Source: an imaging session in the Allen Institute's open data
# When the mouse runs, some VIP cells in V1 stop marking a missing picture, while those in LM carry on

A mouse watches a picture flash every three quarters of a second, and now and then a flash fails to come. One class of inhibitory neuron in its visual cortex, the VIP cell, is known to fill that gap with a ramp of activity. In this mouse, at rest, the ramp was almost identical in primary visual cortex (V1) and in the neighbouring lateromedial area (LM). When she ran, the two groups of cells parted company. The LM cells kept their ramp, while five of the eight V1 cells, those with the strongest ramps, lost most or all of theirs.

The same cells departed from their usual description in two other ways. Two LM cells had a strong preference for one picture, but showed it only as that picture repeated. And although running excited every cell, most fell nearly silent during the fastest run of the session, which came during a closing film. These observations come from 14 cells in one animal, so they show what the circuit can do and say little about how often it does so.

## The circuit and the experiment

VIP cells are named after vasoactive intestinal peptide, which they make. Other work has shown that they inhibit somatostatin cells, which in turn inhibit the excitatory pyramidal cells. An active VIP cell therefore tends to release the local circuit from inhibition. Somatostatin cells also inhibit VIP cells, so the two classes compete. In V1, VIP cells are active during locomotion, favour weak stimuli and are suppressed by high contrast (Millman and colleagues, eLife, 2020).

Experience matters too. In mice performing a picture task, new pictures drive VIP cells, whereas familiar pictures suppress them and leave them to ramp up in the gaps (Garrett and colleagues, eLife, 2020).

The mouse here was a six-month-old female, trained to lick for water when a repeating picture changed. The eight natural pictures shown on this day were not her training set, but she had met them in six earlier sessions. The water spout was withdrawn, so she simply watched, head-fixed and free to run on a disc. Each picture appeared for 0.25 s, followed by 0.5 s of grey. Over an hour the picture changed 359 times and 188 flashes were omitted. Five minutes of plain grey came before and after, and ten showings of a 30 s film ended the session.

Eight VIP cells in V1 and six in LM were imaged together, about 150 µm deep in upper layer 2/3, nine times a second. A calcium indicator reported their activity, given here as the percentage rise in fluorescence above each cell's quiet level. That level is essentially rest during the pictures, and it includes background light, so the percentages understate the true changes. Differences on this scale are given in points. A little screen light reached the microscope. It confirmed stimulus timing to about 20 ms and was subtracted from the cells' signals.

## Pictures hold the cells down

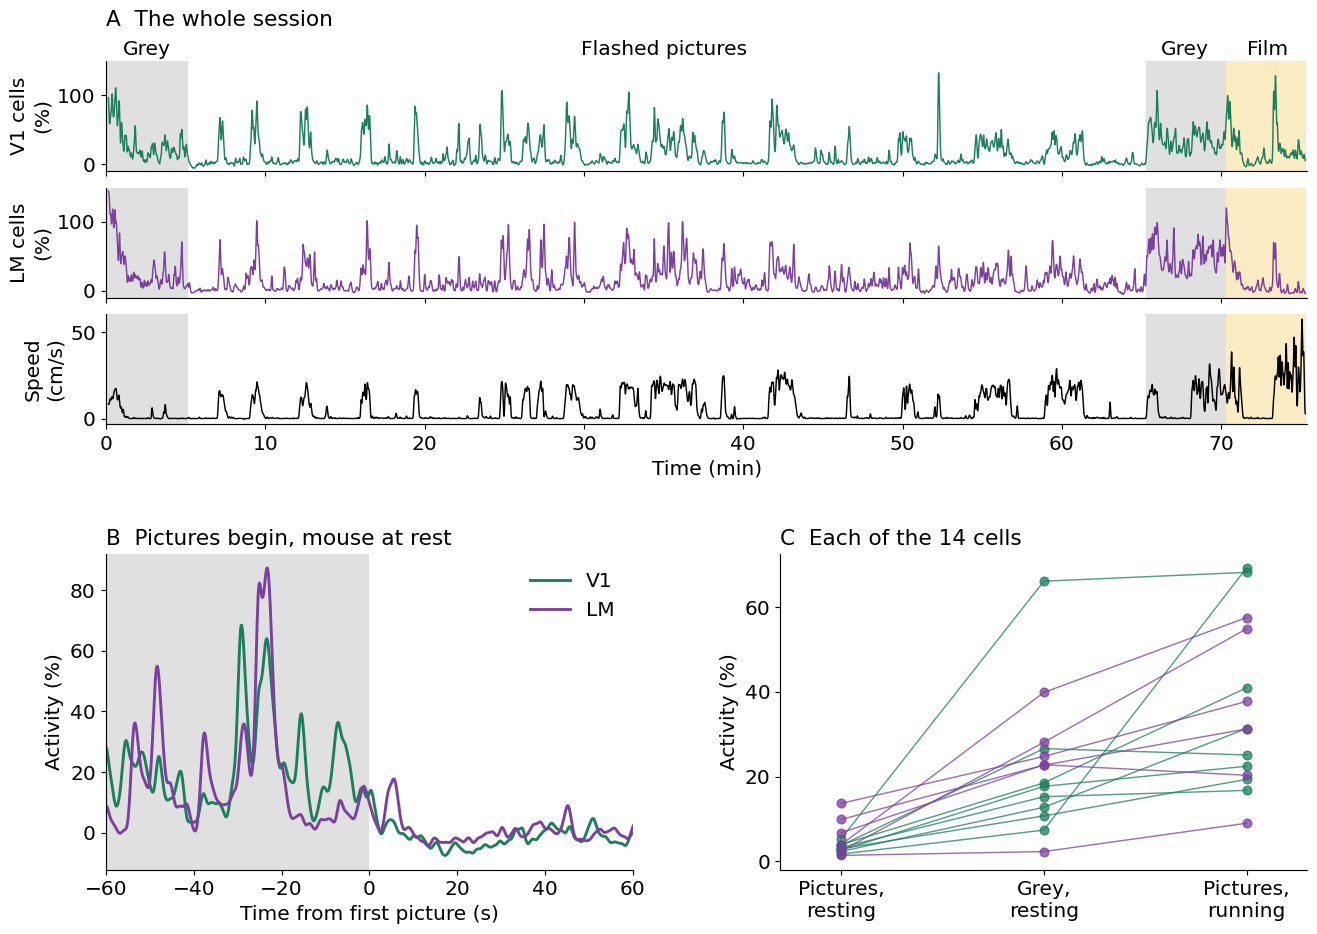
*Average activity in each area through the session (A) and as the pictures begin (B). Each cell's average in three conditions is shown in C, with V1 in green and LM in purple.*

In the resting mouse, VIP cells were busier with nothing to look at. They averaged 17% on the opening grey screen and 2% during the first five minutes of pictures. When the pictures ended an hour later, resting activity went from 3% back up to 32%. Pupil diameter at rest differed by only about 2% or less across either transition, so a change in arousal is an unlikely cause. Thirteen of the 14 cells were clearly more active on grey.

The suppression had a rhythm. Taking rest and running together, seven cells, five of them in LM, reliably followed the flash cycle, with swings of 1 to 5 points. All seven peaked within about 0.06 s of picture onset, having climbed during the preceding grey, and then fell. Prompt excitation by a flash was rare. It appeared in only 2 of the 112 pairings of cell and picture, both in V1 and both for the same picture.

A change of picture, the event that once earned water, did not excite the resting population either. Across 171 changes at rest, activity 0.5 to 1.25 s later was 1.9 points lower than after a repeat (p < 0.001).

This is the pattern reported for familiar pictures, here without any task or reward, although no new pictures were shown to test whether familiarity was the cause. The probable mechanism is that each picture recruits pyramidal cells and, through them, somatostatin cells, which inhibit VIP cells. A fresh picture would recruit them more strongly than one to which they have adapted, explaining the extra dip. Neither of those cell classes was recorded here.

## Running lifts every cell, slowly

The mouse ran for 30% of the picture hour, at an average of 16 cm/s. Running raised mean activity from 5% to 36%, and V1 and LM reached almost the same level. Every cell followed speed more closely than chance, with correlations from 0.28 to 0.87.

The cells lagged well behind the legs. Across 20 bouts, speed reached half its plateau within about a quarter of a second, the pupil in 1.5 s and the VIP population in about 2 s. Individual cells took 0.7 to 3.0 s, but their order did not repeat between alternate bouts, so there is no evidence for a fixed sequence of recruitment. The indicator accounts for some of the lag, although the same signal could halve in about 0.4 s when a picture arrived.

This slow rise suggests a modulatory input. Acetylcholine is a good candidate, since stimulating the basal forebrain excites VIP cells through nicotinic receptors (Alitto and Dan, Frontiers in Systems Neuroscience, 2013). The cells were not a general gauge of arousal, however. While the mouse rested in front of the pictures, their average activity was unrelated to fluctuations of the pupil (correlation 0.02).

## At rest, a missing picture releases both areas together

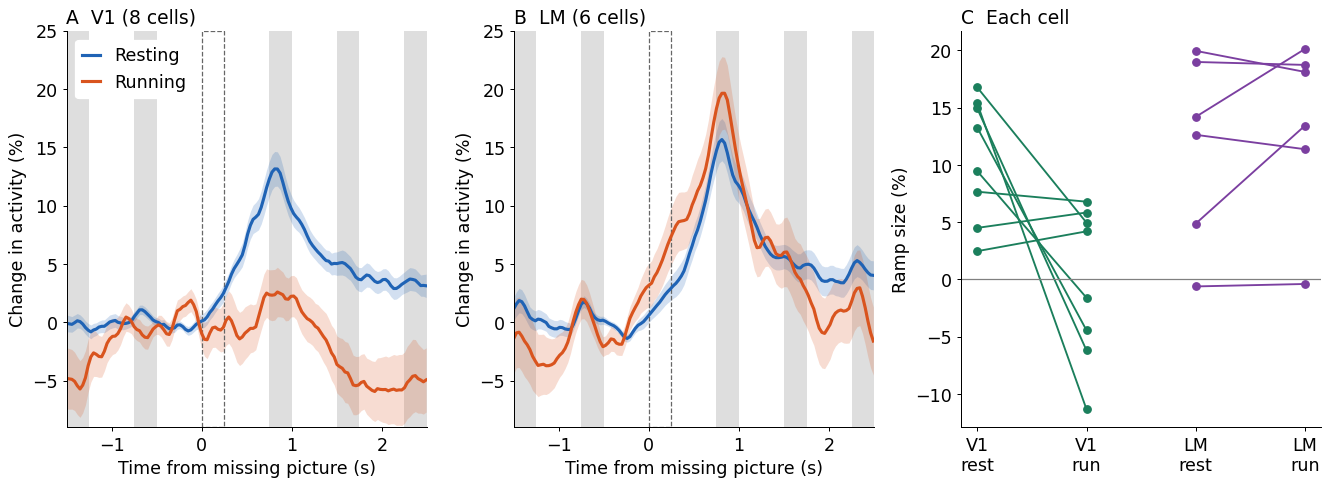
*Activity around an omitted flash (dashed outline), relative to the level just before it. Grey bars are pictures, and coloured shading is the standard error. C shows each cell's ramp at rest and during running.*

Thirteen of the 14 cells ramped up during the 105 omissions that found the mouse at rest. Measured late in the gap and against ordinary flashes, the ramp was 11 points in V1 and 12 in LM. It reached half height 0.49 s after the picture was due. It peaked at 0.81 s, just after the next picture arrived. Neither area clearly led: LM reached half height 0.05 s after V1, with a 95% interval of −0.02 to 0.11 s.

The smooth average hides an intermittent response. A responsive cell stood out from its ordinary fluctuations on only 11 to 34% of omissions, and the whole population on 43%. The two areas tended to respond strongly on the same occasions (rank correlation 0.44, against 0.23 around ordinary flashes), which points to a shared input or to communication between them.

Several features favour release from suppression over a signal of surprise. A slight climb was already under way before the picture was due, most clearly in LM, and it steepened through the gap with no distinct burst at the missed moment. Its size did not depend on how often the picture had repeated, or on the time since the last omission (both correlations within 0.04 of zero). Nor did it depend detectably on which picture was missing.

The ramp also headed towards the grey-screen level. It peaked at 18%, against 23% for rest on prolonged grey. Cells that were more active on grey had larger ramps (rank correlation 0.60), whereas a cell's activity during running predicted nothing (0.07).

An omission probably just gives these cells time to return towards their blank-screen state. That agrees with electrical recordings in this task, in which firing in visual cortex ramps through the omitted moment without interruption (Science Advances, 2025; PMC12094227). Because the rhythm never varied here, a learned expectation of timing cannot be excluded.

## Running removes most of the V1 ramp and spares LM

During the 54 omissions that came while the mouse ran, the LM ramp was 14 points (95% interval across running bouts 6 to 23), as large as at rest. The average V1 ramp was zero (−4 to 2). Running affected the two groups differently (p < 0.001 across trials). The V1 loss appeared in both halves of the hour, although the LM ramp during running shrank from 23 points in the first half to 8 in the second.

A simple ceiling does not explain it. Just before these omissions, the two groups were about equally active, at 39% in V1 and 36% in LM. Every V1 cell exceeded 120% at other times. Even in the half of running trials when V1 started lowest, its ramp was only 2 points, against 13 in LM. Omissions caused no detectable change in speed within the first second and no shift of the tissue. The ramps also belonged to the cell bodies, which brightened more than ten times as much as their surroundings.

Two things limit the claim. V1 activity happened to be somewhat high just before the running omissions, and other choices of baseline leave a residual ramp of up to 3 points. More importantly, V1 was not uniform. The five cells with the largest resting ramps, 10 to 17 points, dropped to between −11 and 5. The three with the smallest resting ramps kept theirs, at 4 to 7 points. In LM, all five responsive cells kept theirs.

With cells as the unit of comparison, the difference between areas is only suggestive (p = 0.08), and each area is represented by one small patch. A survey of this task in many mice found no overall difference between V1 and LM omission responses (iScience, 2025; PMC11787536). The split could therefore lie between kinds of VIP cell that were unevenly sampled in the two areas.

Either way, the drive from running and the release from pictures do not simply add in every cell. One guess is that running changes the inhibition these V1 cells receive, so that it no longer relaxes within a single gap. Locomotion is known to increase somatostatin cell responses to large stimuli in V1 (Neuron, 2018; PMC5946730), which would fit. If the guess is right, a brief blank would add disinhibition in both areas of a resting mouse, but mainly in LM of a running one.

## A picture preference that builds over several flashes

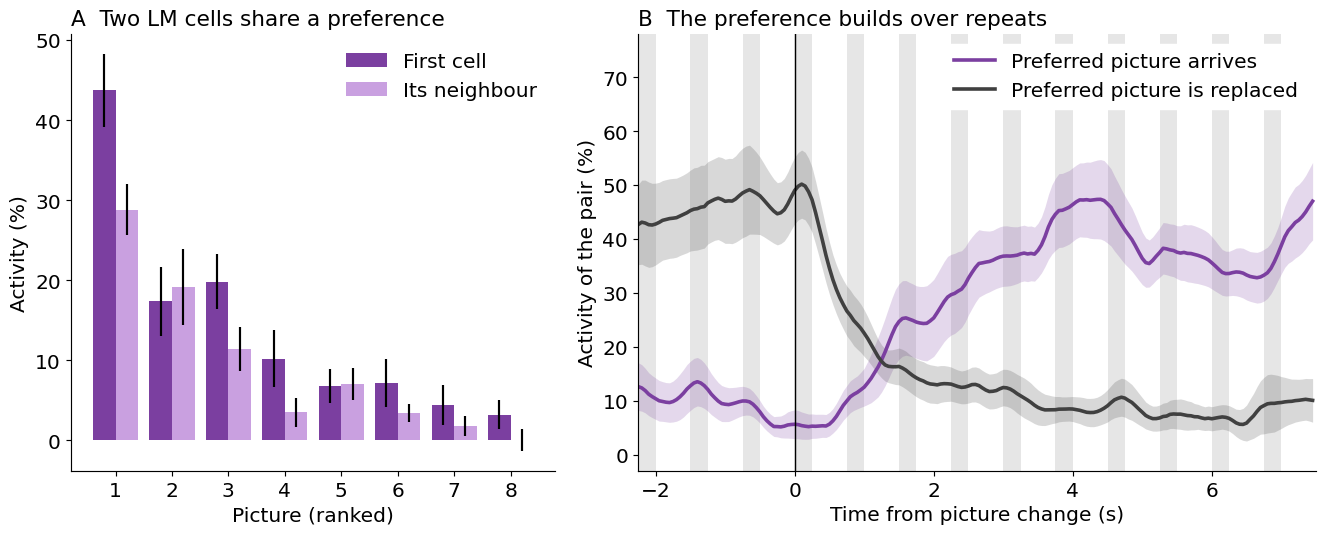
*Two neighbouring LM cells in the resting mouse. A shows their sustained activity for each picture. B shows their average when the preferred picture arrives or is replaced, with 26 changes of each kind.*

Although single flashes rarely excited them, many cells were sensitive to which picture was repeating. In 7 of the 14, resting activity from 1.5 to 7.5 s after a change depended on the picture (p < 0.01 against shuffled pictures).

The clearest cases were two LM cells lying less than three cell widths apart. They averaged 44% and 29% while one particular picture repeated, against 10% and 7% for the others. Picture identity explained over a third of the variation in each cell's sustained activity. Their preferences across the eight pictures were nearly the same (correlation 0.93). They were separate cell bodies, and their frame-to-frame fluctuations were only weakly related (0.12), so one was not merely an optical echo of the other.

The preference was absent on the first flash, clear by the second, and went on growing. Over the first six flashes of the preferred picture, the pair averaged 6, 16, 26, 34, 38 and 47%, before settling near 40%. The rise was half complete after 1.7 s, whereas the fall when another picture took over was half complete in 0.8 s. Accumulating calcium probably contributes to this build-up, so firing may level off sooner than fluorescence does.

The population told the same story. On held-out trials, its sustained activity identified the picture 39% of the time, where chance is 12.5%. Activity in the grey gaps alone, when no light from the picture could leak in, still gave 30%. The first flash alone gave 15%, close to chance, while the sixth alone gave 21%.

The pair did not need the preferred picture to be on the screen. When one of its flashes was omitted at rest, their activity rose by a further 26 points (11 omissions), not reliably more than the 14 points for other pictures. A plausible reading is that this picture leaves the cells least inhibited between flashes, or excites them after it disappears. Their activity would then describe the last few seconds of viewing. Their shared preference could come from sampling the same local pyramidal and somatostatin cells.

Behaviour is a real rival explanation for such preferences, which is why these figures come from rest. When one picture arrived, the already running mouse sped up by about 5 cm/s, while the others were followed by a slight slowing, a borderline difference based on 14 arrivals. It was the same picture that promptly excited two V1 cells, and it was the LM pair's second favourite.

## Most cells fell quiet during the last and fastest run

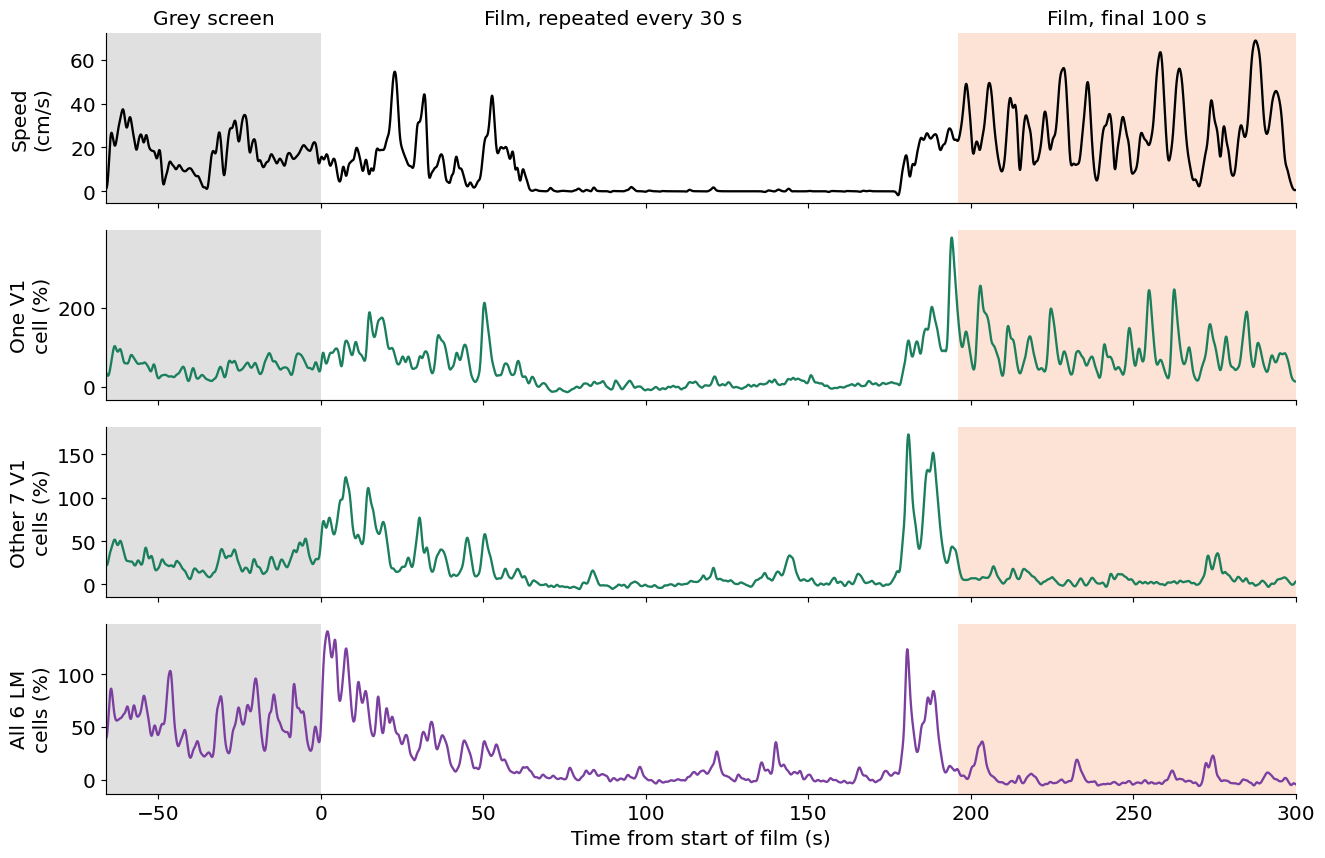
*Running speed and activity at the end of the session. One V1 cell stays active through the final run, while the others subside after an opening burst. Vertical scales differ.*

For most of the film, VIP activity still rose and fell with running. The first showing, which found the mouse running, did not suppress the cells at all. They averaged 67%, falling to 29% on the second showing and to 8% or less once she stopped.

About three minutes into the film she set off again, and the population burst into activity for some 17 s. She then ran on for about 100 s at an average of 28 cm/s, with sprints near 70 cm/s. Before the film her top speed had been about 40 cm/s. Yet 13 of the cells together averaged only 4%, and the LM cells 1%. They were just as quiet in the slower stretches between sprints. At a comparable stage of running bouts late in the picture hour, the same 13 had averaged 23% at a much lower average speed.

One V1 cell stayed active throughout, averaging about 90%. It was the cell that had followed running most faithfully all session, and it had one of the weakest omission ramps. The imaged field had jumped sideways about a minute into the film, and most cells ended the session dimmer, so a change of focus may exaggerate the silence. But this cell's activity, and the population burst that came after the jump, argue against a general loss of the optical signal.

This happened once, and fast running, film repetition and elapsed time cannot be separated. A reasonable guess is that a continuous film, with no grey gaps, sustains enough inhibition to override the running input once the first surge has passed. The exceptional cell would be one in which that input dominates. Strong activity during the first showing means that the film alone is not a sufficient explanation.

## One nearly indifferent cell, and a turnover that was probably optical

Only one cell, in LM, ignored omissions. It barely distinguished grey from pictures and had no reliable picture preference at rest. Even this cell followed running (correlation 0.46), so no recorded cell was unresponsive to everything. It also faded to less than a third of its initial brightness, and weak visual responses could have been missed.

Such changes were widespread. Over the hour, eight cells more than doubled their resting brightness above their surroundings and four fell below half, most likely because the focal plane drifted through the tissue. Responses to running ended at between 0.2 and 2.2 times their early size. This could pass for one group of VIP cells handing over to another. But the change in response closely tracked the change in brightness (correlation 0.89), so the session gives no good evidence of such a handover. Comparisons between interleaved events, including resting and running omissions, are much less exposed to this drift.

Drift does not readily explain an overall decline. The population's response to running fell from 43 points in the first 20 minutes of pictures to 22 in the last 20, and only two of the eight brightening cells clearly gained. The omission ramp at rest did not shrink. The drive from running may therefore have weakened over the hour, although the late estimate rests on a few long bouts.

## What the session suggests

These VIP cells behaved as though set by a contest between a slow drive linked to running and a suppression that the pictures renew with every flash. That simple account covers their activity on grey, their dip after a change and their ramp during omissions at rest. It does not cover the differences among them. Five V1 cells lost most or all of the ramp during running, an LM pair tracked which picture was repeating, and one V1 cell followed running whatever was on the screen. Whether those differences reflect cortical area, VIP subtype or local wiring is the question this mouse leaves open.

